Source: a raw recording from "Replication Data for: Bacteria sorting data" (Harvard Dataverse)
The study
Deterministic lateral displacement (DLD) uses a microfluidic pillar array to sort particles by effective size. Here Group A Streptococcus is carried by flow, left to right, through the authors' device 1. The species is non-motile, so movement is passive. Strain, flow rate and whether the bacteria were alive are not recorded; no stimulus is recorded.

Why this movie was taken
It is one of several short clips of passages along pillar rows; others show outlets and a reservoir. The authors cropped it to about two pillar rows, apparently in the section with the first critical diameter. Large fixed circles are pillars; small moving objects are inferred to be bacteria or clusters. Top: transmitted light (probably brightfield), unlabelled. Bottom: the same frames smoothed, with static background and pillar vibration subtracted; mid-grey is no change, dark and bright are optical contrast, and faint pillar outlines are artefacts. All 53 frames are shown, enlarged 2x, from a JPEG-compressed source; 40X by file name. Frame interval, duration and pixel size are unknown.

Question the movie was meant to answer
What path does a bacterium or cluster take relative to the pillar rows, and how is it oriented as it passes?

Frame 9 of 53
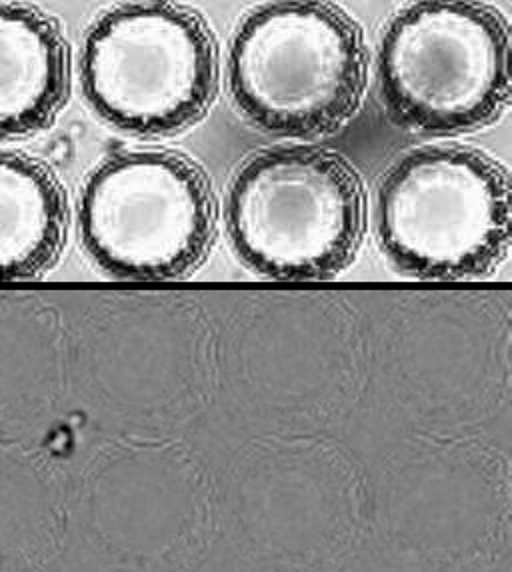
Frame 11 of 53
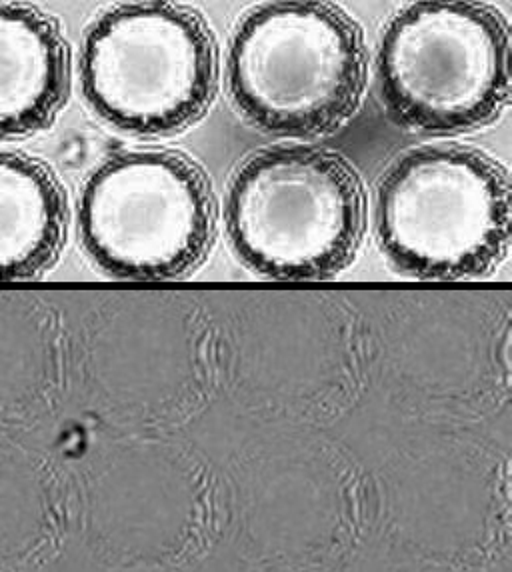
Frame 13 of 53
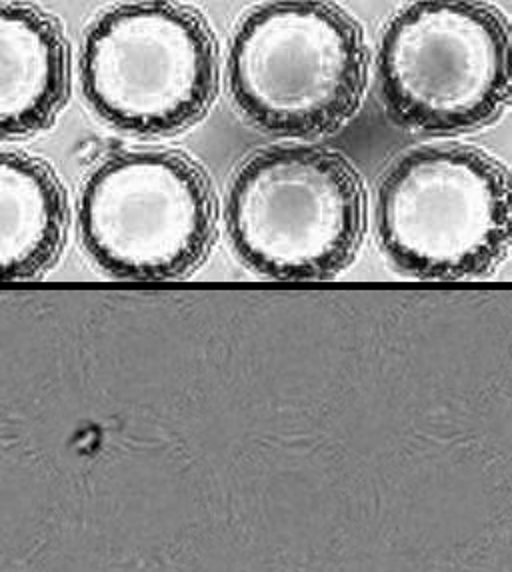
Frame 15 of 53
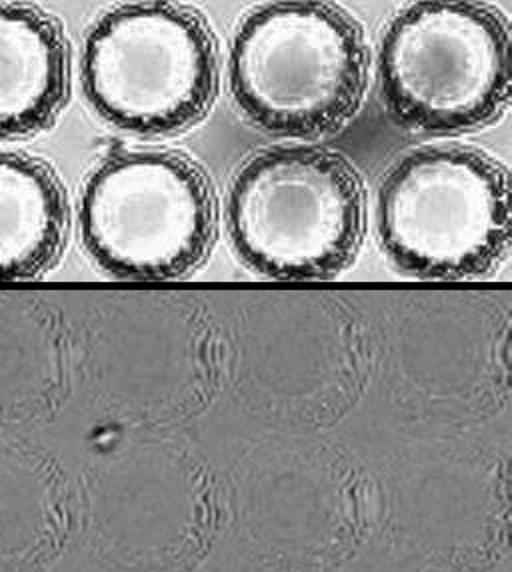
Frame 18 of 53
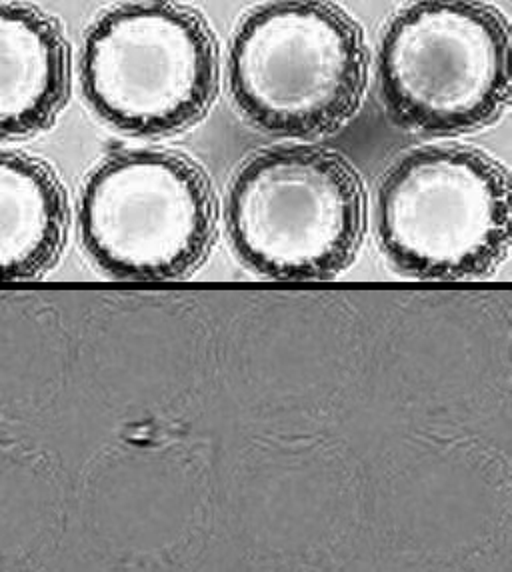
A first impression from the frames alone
The body crosses its lane from the lower-row side to the upper-row side without a visible bump. Seen: at equivalent mid-pore positions the body lies toward the lower row in the first pore, near mid-lane in the second and third, and toward the upper row in the fourth. By the earlier estimate it climbs about 2 degrees, while the rows slope about 0.7 degrees. Known: in slow viscous flow through a repeating array, a small passive object should regain nearly the same relative streamline, apart from the slight shift set by the array tilt. Inference: an extra net shift suggests many weak pillar interactions, steric or hydrodynamic, rather than one bump per pillar. It could also be a transient before the object settles into a locked path. A change in cluster shape or a tilted local flow could mimic it. The clip is labelled displaced by its authors, yet the object does not hug the lower row.

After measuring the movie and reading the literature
Clump rises while the bead ahead sinks
In one clip a small clump of streptococci rises across its lane between two pillar rows while the bead just ahead of it sinks by more, so the line joining them turns, and whether the two together move sideways at all could not be settled.

What decides the reader's idea, whether the cluster as a whole shifts sideways, could not be measured. That needs proof that the bead ahead is attached, and the relative weight of body and bead. Neither was obtained, and this is one body in one movie.

The movement the reader saw is there. After subtracting the rows' slope of 0.58 degrees, the body's offset from mid-lane goes from -7.5 px to -3.7, -2.7 and +1.4 px in four pores (2x pixels). The slope relative to the rows is 1.0 degree, and 0.84 to 1.18 when any one episode is left out. The raw panel agrees, so background subtraction did not create it. It is not a steady climb: within pore 1 the body falls 4 px, and little is gained between gaps 2 and 3. The crossing to the upper side is marginal, at the picture's edge.

The reader did not mention that the smaller bead just ahead moves the opposite way, from +10 to -11 px (raw panel). The joining line turns from +44 to -24 degrees. One end of a turning pair would rise like this without any net transport. But whether the pair's mean height is flat depends on the body's share of the weight: the slope is -0.49 degrees at 0.6, about zero at 0.7 to 0.75, and +0.46 at 0.85. Measured shares run from 0.49 to 0.97. Nor do body and bead move oppositely within each pore: detrended correlations are -0.54, +0.15 and +0.41. Spacing varies from 20 to 39 px, and constant lag fits about as well as constant distance, so two separate cells with crossing paths remain possible.

The climb appears in 0 of 3 other movies. In the same field a more compact cluster enters and leaves at about -4 px, which argues against tilted flow. Two clips elsewhere show clusters hugging the lower row, with gap heights constant to about 1 px over two and three gaps. None holds a comparable pair.

Optics could contribute. Objects turn from dark to bright over one stretch of lane in both same-field clips, though dark-contrast frames alone still give 1.2 degrees. The movie is a flat projection, so depth tilt is unseen.

I favour reorientation of a coupled pair, about 45%; crossing of unlinked objects 25%; optics 15%; true cluster migration 12%. Unequal dumbbells are known to turn big end upstream (PMC6394751). What is new is one example among pillars. The source paper was not found.

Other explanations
1. Two unlinked objects whose paths cross, about 25%. FOR: varying spacing, lag 2.9 +/- 0.4 frames, no consistent opposition within pores. AGAINST: they stay together over three pillars and keep 27 px apart while tilted in pore 1. If true, the body's shift is real for that object.
2. Contrast change or overlap shifting the optical centre, about 15% as main cause, very likely a contributor. FOR: both same-field movies go from dark to bright at x about 240-400; other2's apparent offset reaches -13 there and returns to about -3, though that cluster also merged with a small cell. AGAINST: dark-contrast frames alone still give 1.22 deg.
3. Net translation of the cluster by pillar interactions, or a transient before locking (the reader's idea), about 12%. FOR: by area the body weight in pore 1 is 0.86, which leaves about +0.5 deg. AGAINST: opposite bead motion, 0 of 3 repeats, little gain between gaps 2 and 3.
4. Tilted local flow, about 3%. AGAINST: other2's cluster does not climb in the same lane; its small objects do not climb from pore 1 to 2.

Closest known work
Nearest opened: PMC6394751 (passages). Same: unequal dumbbells in a shallow channel turn with the larger disk upstream. Differs: lithographed disks, no pillars; here the pair reaches -24 deg, past alignment.
PMC5052630 (passages): red cell orientation and dynamics alter paths in a pillar array. Differs: deformable cells, larger row shift.
PMC13118485 (passages): microsphere clusters in an N=60 array, 0.83 deg tilt; says shape affects motion and aggregates may change shape; cites Akbari et al. 2026 on bacterial clusters (not opened). Differs: outlet statistics, no single tracks.
PMC9611613 (passages): says rotation likely increases displacement, citing Zeming 2013 and Beech 2018 (neither opened).
PMC8000912 (abstract opening only): review of non-spherical particles in channels.
LEFT AS NEW: only one track of a bacterial pair turning between pillars; no new principle.

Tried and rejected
Crude energy tracking jumped between objects and edge artefacts; replaced by windowed centroids, edges and a bead track with a raw-panel check. Frame 48 in a check was a mis-track. Pillar cross-correlation failed; slopes rest on circle fits. other3/4 pillar fits scatter by several px, so only within-movie gap heights are used; pore heights vary (other4 46-61; other3 51-59) and would not support 'no climb'. My first draft called 0.67-0.75 the plausible body weight; checks do not justify so narrow a range, so the claim of a flat mean height is withdrawn. Attachment test inconclusive. Not possible here: small tracers along the whole lane, a full array period, depth position.

